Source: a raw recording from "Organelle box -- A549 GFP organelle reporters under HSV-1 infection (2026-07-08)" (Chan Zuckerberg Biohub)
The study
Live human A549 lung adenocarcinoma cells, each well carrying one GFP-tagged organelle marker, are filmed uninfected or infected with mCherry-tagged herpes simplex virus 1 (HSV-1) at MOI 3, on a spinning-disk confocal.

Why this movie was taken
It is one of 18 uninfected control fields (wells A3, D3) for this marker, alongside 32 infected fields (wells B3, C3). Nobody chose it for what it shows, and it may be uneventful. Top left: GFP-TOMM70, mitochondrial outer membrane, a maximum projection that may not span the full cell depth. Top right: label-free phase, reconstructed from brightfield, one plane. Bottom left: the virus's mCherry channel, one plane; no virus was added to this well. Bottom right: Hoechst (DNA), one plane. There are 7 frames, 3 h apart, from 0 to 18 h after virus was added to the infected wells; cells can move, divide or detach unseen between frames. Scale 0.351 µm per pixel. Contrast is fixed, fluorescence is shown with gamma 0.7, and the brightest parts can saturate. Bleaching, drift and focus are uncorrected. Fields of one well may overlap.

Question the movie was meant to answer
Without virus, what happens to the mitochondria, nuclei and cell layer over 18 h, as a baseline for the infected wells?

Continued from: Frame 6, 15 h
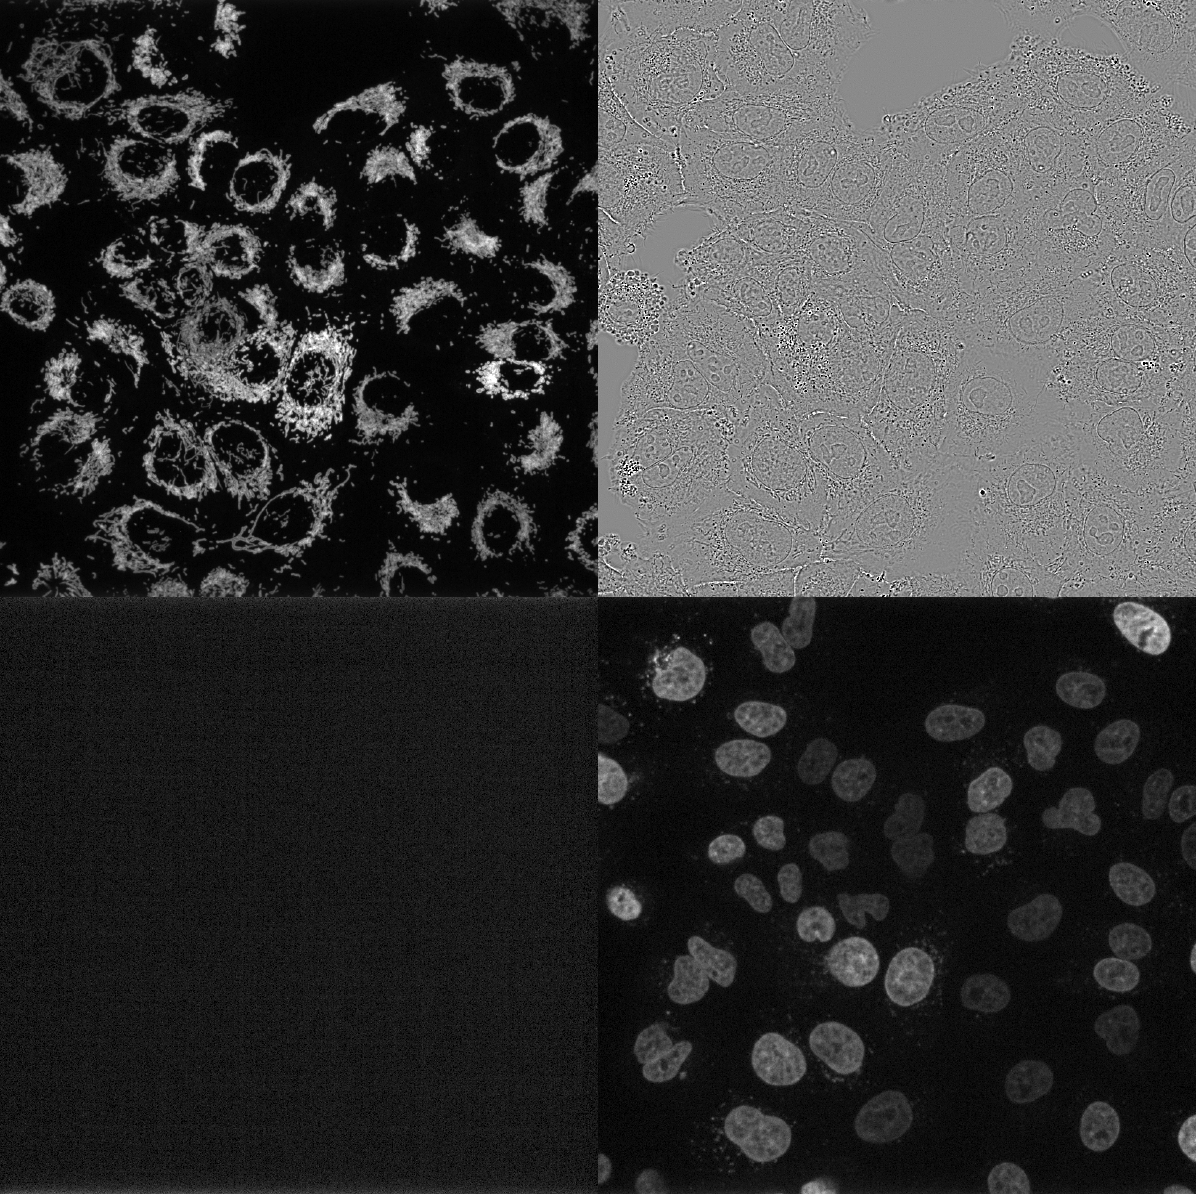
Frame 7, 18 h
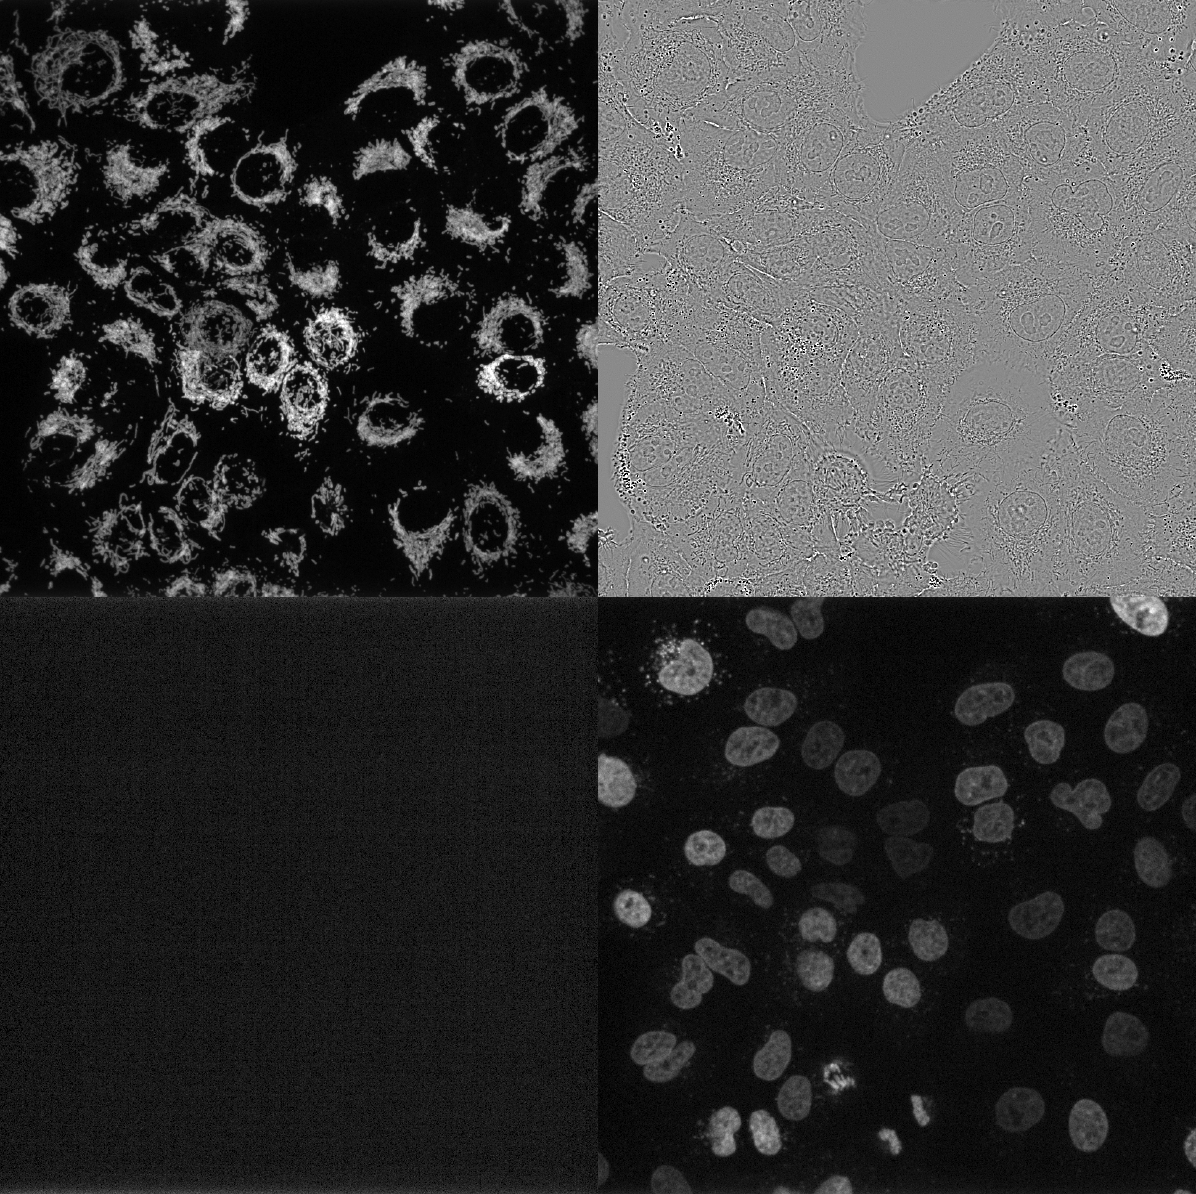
The uninfected cells end the movie in a burst of division, so the layer is still proliferating at 18 h. The TOMM70-bright pair, in interphase until now, has become four smaller bright cells. Each has a compact nucleus and a tubular mitochondrial ring or cap, so strong TOMM70 expression and the beading of their mitochondria did not block mitosis. The third bright cell, at the right, remains in interphase with beaded mitochondria.

All four cells below the pair have also divided or entered mitosis. One has rounded up with irregular condensed chromosomes, probably in prometaphase, and its mitochondria are scattered short pieces. Its left neighbour's single large nucleus has given way to two smaller ones. Of the two cells with long branched networks, the right-hand one is in late anaphase or telophase, with a small mitochondrial cluster beside each chromatin mass; its network was broken up and partitioned within 3 h, probably through mitotic fission. The left-hand one has probably divided into two, and its daughters already carry long threads again, so any mitotic fragmentation there was brief.

The gaps have narrowed further, to about 5% of the field, and mCherry stays at background. Fragmented mitochondria, rounding and condensed DNA thus also arise from ordinary mitosis, which infected wells must be judged against.

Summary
Uninfected A549 cells cycle, migrate and spread, taking apart and rebuilding their perinuclear mitochondrial network at each division. At 0 h they form a gapped layer, with mitochondria marked by GFP-TOMM70 in rings or one-sided caps around mostly oval nuclei. Presumed daughters appear from 3 h onward. Mitosis is caught directly at 3 h (a rounded cell with condensed chromosomes at the right edge), 6 h (another such cell, and an anaphase/telophase cell), 9 h (telophase), 12 h (metaphase) and 18 h (prometaphase and telophase). In these cells the mitochondria are generally short pieces or compact clusters shared between the two sides. Known CDK1–DRP1 fission (PMC8595210) probably contributes, but was not measured. Within 3 h, daughters have re-spread and regained rings or caps. Between 15 and 18 h the TOMM70-bright pair divides into four. By 18 h about 57 nuclei are visible against 37 at 0 h, including partial ones at the edges, and open substrate has shrunk from about 27% to 5% of the field. Division probably drives much of this, but cells also cross the field edges.

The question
Partly answered. Without virus, mitochondria stay mainly tubular and perinuclear in interphase at all times, varying in length between cells. Short, scattered mitochondria accompany mitosis and are reversible: the rounded cell at 6 h has become two daughters with a ring and a cap at 9 h. In three mitoses the captured GFP also fell to about half and returned in the daughters, probably because rounded cells exceed the projected depth. TOMM70-bright interphase cells look beaded or looped from 0 h, so this is not a late change. The third bright cell, which never divides here, loses roughly 40% of its GFP signal; bleaching or falling expression could explain this, so GFP brightness alone is a poor baseline. Most nuclei remain oval, though lobed ones exist from 0 h. The layer fills in through 18 h without obvious widespread death, and mCherry stays at background. Two other uninfected fields closed similarly (25% to 8% and 23% to 2% open), whereas in one infected field mCherry rose and open space grew from 30% to 38%. This baseline is clear in kind, but sampling every 3 h gives no reliable division rate or fission dynamics.

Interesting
1. Neighbours divide nearly together. Six adjacent cells, forming three close pairs at 0 h, divide or enter mitosis between 15 and 18 h. Paired sisters with inherited cycle timing could explain this. I am confident of the clustering, but not of sisterhood. Test: FUCCI lineage tracking at 5–10 min intervals.

2. The cell that divided at lower left by 6 h leaves two nuclei still pressed together at 18 h, with mitochondria flanking both. They could share one cytoplasm after failed cytokinesis. Confidence is low: close sisters would look similar, and at 6 h the cell was already two rounded halves, so failure would require the furrow to regress. Test: a membrane marker with z-stacks, plus lamin staining.

3. An upper-left cell has Hoechst-positive puncta outside its nucleus at 0 h; after it probably divides by 3 h, one daughter carries them to 18 h. Fainter puncta surround several other nuclei, and similar ones occur in other fields, including an infected well at 0 h. They could be dye in lysosomes, mitochondrial nucleoids, cytosolic DNA or mycoplasma. They show no consistent overlap with TOMM70, but comparing one plane with a projection is a weak test. They matter because they could be mistaken for viral DNA. Test: LysoTracker, TFAM and anti-DNA staining, unstained controls and mycoplasma PCR.

